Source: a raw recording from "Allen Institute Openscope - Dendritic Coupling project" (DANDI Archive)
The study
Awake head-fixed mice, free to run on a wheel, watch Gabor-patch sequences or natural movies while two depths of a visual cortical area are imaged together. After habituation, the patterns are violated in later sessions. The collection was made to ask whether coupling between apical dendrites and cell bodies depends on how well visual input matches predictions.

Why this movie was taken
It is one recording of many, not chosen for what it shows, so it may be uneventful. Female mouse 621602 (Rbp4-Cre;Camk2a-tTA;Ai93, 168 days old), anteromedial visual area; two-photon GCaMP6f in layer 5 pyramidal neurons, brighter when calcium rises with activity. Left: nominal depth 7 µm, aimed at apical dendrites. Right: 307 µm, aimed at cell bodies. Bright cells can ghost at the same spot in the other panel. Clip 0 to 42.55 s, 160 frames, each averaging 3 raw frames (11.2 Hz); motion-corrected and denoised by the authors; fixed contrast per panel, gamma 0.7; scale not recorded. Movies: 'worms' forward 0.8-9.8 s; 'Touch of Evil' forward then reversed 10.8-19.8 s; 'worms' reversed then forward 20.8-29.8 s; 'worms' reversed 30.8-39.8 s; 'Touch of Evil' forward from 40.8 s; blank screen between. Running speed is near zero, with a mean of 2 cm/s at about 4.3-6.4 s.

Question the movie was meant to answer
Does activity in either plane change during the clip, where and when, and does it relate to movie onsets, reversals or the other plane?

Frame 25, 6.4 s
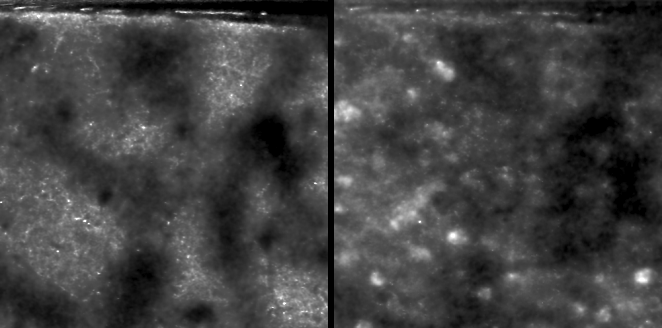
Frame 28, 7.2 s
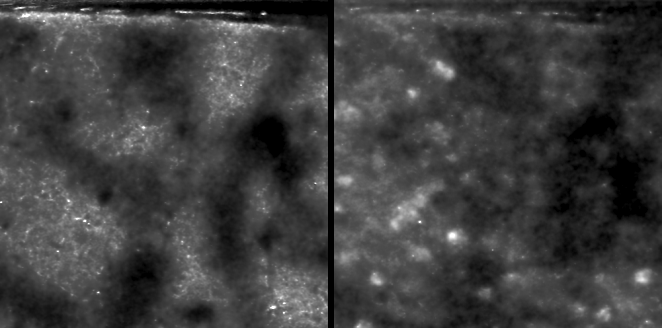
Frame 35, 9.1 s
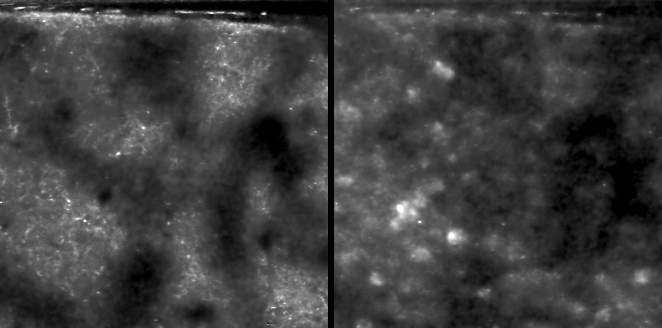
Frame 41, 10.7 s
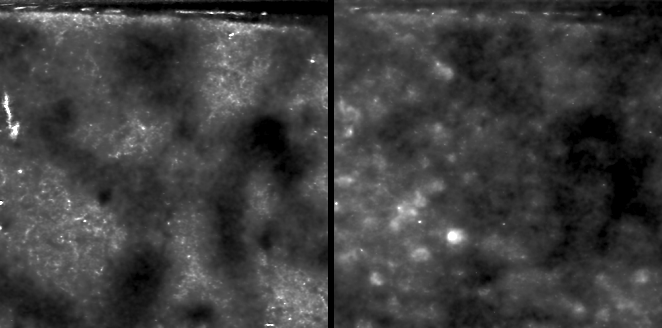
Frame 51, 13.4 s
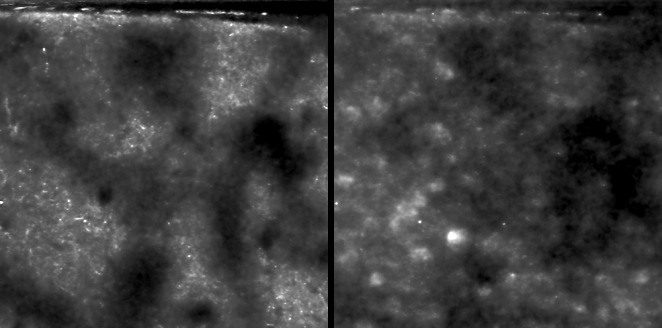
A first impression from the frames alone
One tuft branch stays active for several seconds in separate surges, with no matching somatic burst in the deep plane. Frames: the process is faint from about 7.8 s, strong by 9.9 s, eases, surges along its whole visible length at 10.7 s and fades by about 14.5 s. Almost every other tuft event in the clip is a short segment lasting under a second or two. No comparably strong new soma accompanies the 10.7 s surge, and the strongest somatic burst (11.0 s) follows it. Established: in primary visual cortex very few layer 5 tuft events lack a somatic partner. Inference: either the soma lies outside the field, or this is a long plateau-like dendritic state that decouples from the soma. The repeated surges favour renewed drive over slow clearance.

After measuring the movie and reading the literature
Two quick dendrite surges, lengthened by image denoising
A bright dendrite in the outer cortex flashed twice within about two seconds with no matching cell body in view, and its faint glow for seconds before and after looks like an artefact of the image-cleaning software rather than a long-lasting dendritic state.

Three decisive tests could not be run: tracing the branch to its soma, reading undenoised and unclipped fluorescence, and searching the full session. What follows rests on one branch and one episode.

The two surges are real. The process and its knot rise together at frame 38 (9.9 s), fall by about 40%, and rise again at frame 41 (10.7 s), 79 robust SD above baseline, with half the pixels clipped. Motion is at most 0.15 px. A neighbouring spot repeats both surges. A fall and a second fast rise favour renewed drive over slow clearance. Averaging three raw frames blurs by about 0.27 s and could not create this pattern.

The long duration probably is created by processing. The signal exceeds a quarter of its peak for about two seconds, frames 37-44. The rest is a faint ramp and tail at 7-14% of peak. Around brief, isolated events the same kind of shelf precedes 197 of 214, in both planes and all six movies, and on average begins and ends about thirty raw frames away whatever the frame rate. In this movie's superficial plane its median is 15% of peak, in 11 of 11 events. Calcium has no reason to follow a frame count; a denoiser that borrows past and future frames does. Bias of that kind is described in general, but this dataset's algorithm was not identified, so the cause is inferred, and a small real build-up cannot be excluded.

How far the event spread is open. Six distant patches follow the process in overall time course, more than shifted controls, and five rise with the first surge. But only one, the nearby spot, shows both surges. The others plateau or climb, and on frame-to-frame changes the match was not significant. One widespread tuft event, several neurons active together, or a local event all remain possible. V1 work makes widespread events the usual case: branch-specific transients are under 3%.

No soma-sized onset accompanies the first surge. The bright soma near (120,237) makes its large jump one frame after the second surge began, with four tuft patches that ignored the first; it also rises weakly at frames 38 and 41. A deep spot beneath the knot follows both surges. It copies the process's shape, so crosstalk is likeliest, but it is unusually strong and could be a trunk.

The simplest account is two ordinary transients in a cell whose soma was not imaged. Decoupling is untested. The surges fall beside a movie offset and an onset, but none of seven other transitions gave a response. The practical lesson is not to read faint ramps near bright events in these files as dendritic build-up.

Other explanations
1. Several neurons driven at about the same time, about 35% as the account of the distant patches. For: different time courses in 5 of 6 patches; a second tuft group at frame 42. Against: first onsets of 5 patches within about a frame.
2. Event confined to this branch and the nearby spot, soma not imaged, about 20%. For: only the spot shares both surges. Against: branch-specific events are rare in V1.
3. Plateau-like state decoupled from the soma, about 5%. For: no soma seen. Against: the seconds-long part is within shelf size; one thin plane cannot show that a soma was silent.
4. Soma near (120,237) is the parent, about 5%. For: r=0.64, weak deep rises at frames 38 and 41. Against: its large jump is at frame 42, with a different patch group.
5. Deep spot under the knot is the parent's trunk, not crosstalk, about 20% (compatible with the main account). For: r=0.93; deep/superficial ratio 0.11-0.22 in most knot comparisons versus a movie median of 0.03; near zero to 0.06 at nine other superficial events. Against: the deep image also copies the upper process within 1-2 px, and clipping inflates the ratio.
6. Response to movie offset (9.8 s) and onset (10.8 s). Against: 0 of 7 other listed transitions respond (under 1 SD). One coincidence.
7. Real slow build-up under the shelf, about 10%: cannot be excluded without raw data; 17 of 214 brief events lacked a pre-shelf.
8. Edge or motion artefact, about 1%.

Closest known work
PMC6974354 (opened), nearest. Same: layer 5 tuft transients in awake visual cortex with a second depth imaged; tuft events are mostly widespread (sibling r=0.92), branch-specific under 3%, and almost all are also seen in the soma. Different: sparse, reconstructed V1 neurons; here labelling is dense, area AM, nothing traced. New here: nothing biological; only one more untraced event.
PMC10555843 (opened by keyword): DeepInterpolation-type denoisers predict a frame from past and future frames and become biased when dynamics are fast for the frame rate. Same general mechanism; the passages read do not describe the shelf measured here.
PMC12552699 (opened by keyword): over-smoothing by self-supervised denoisers, general.
PMC10192216 (opened by keyword): sister dataset; dendritic segments may include several from one neuron.
PMC8833814, the DeepInterpolation paper: could not be opened; a plus/minus 30 frame window is a recalled lead only.
PMC13537764 and PMC13612898: seen in search only, not opened.

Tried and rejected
Edge moving into view: rejected by shifts. Multi-second plateau: not needed, given shelf in 197/214 events. Tuft-wide two-burst event in one neuron, my earlier reading: downgraded because 5 of 6 distant patches lack the dip and second surge and the frame-change test gave 2 patches, matched by 8.7% of shifts. Soma at (120,237) as parent: disfavoured by timing. Deep partners for multi-fragment events: 6 of 8 in this movie against 0.54 by chance, uninformative. Onset counts of 8 and 9 per three frames barely exceed the shuffle 95% of 7 and count the process itself several times. Ghost versus trunk: unresolved because of clipping; the ratio varies widely between movies, with a median of 0.86 in other4. Field matching across days: failed.

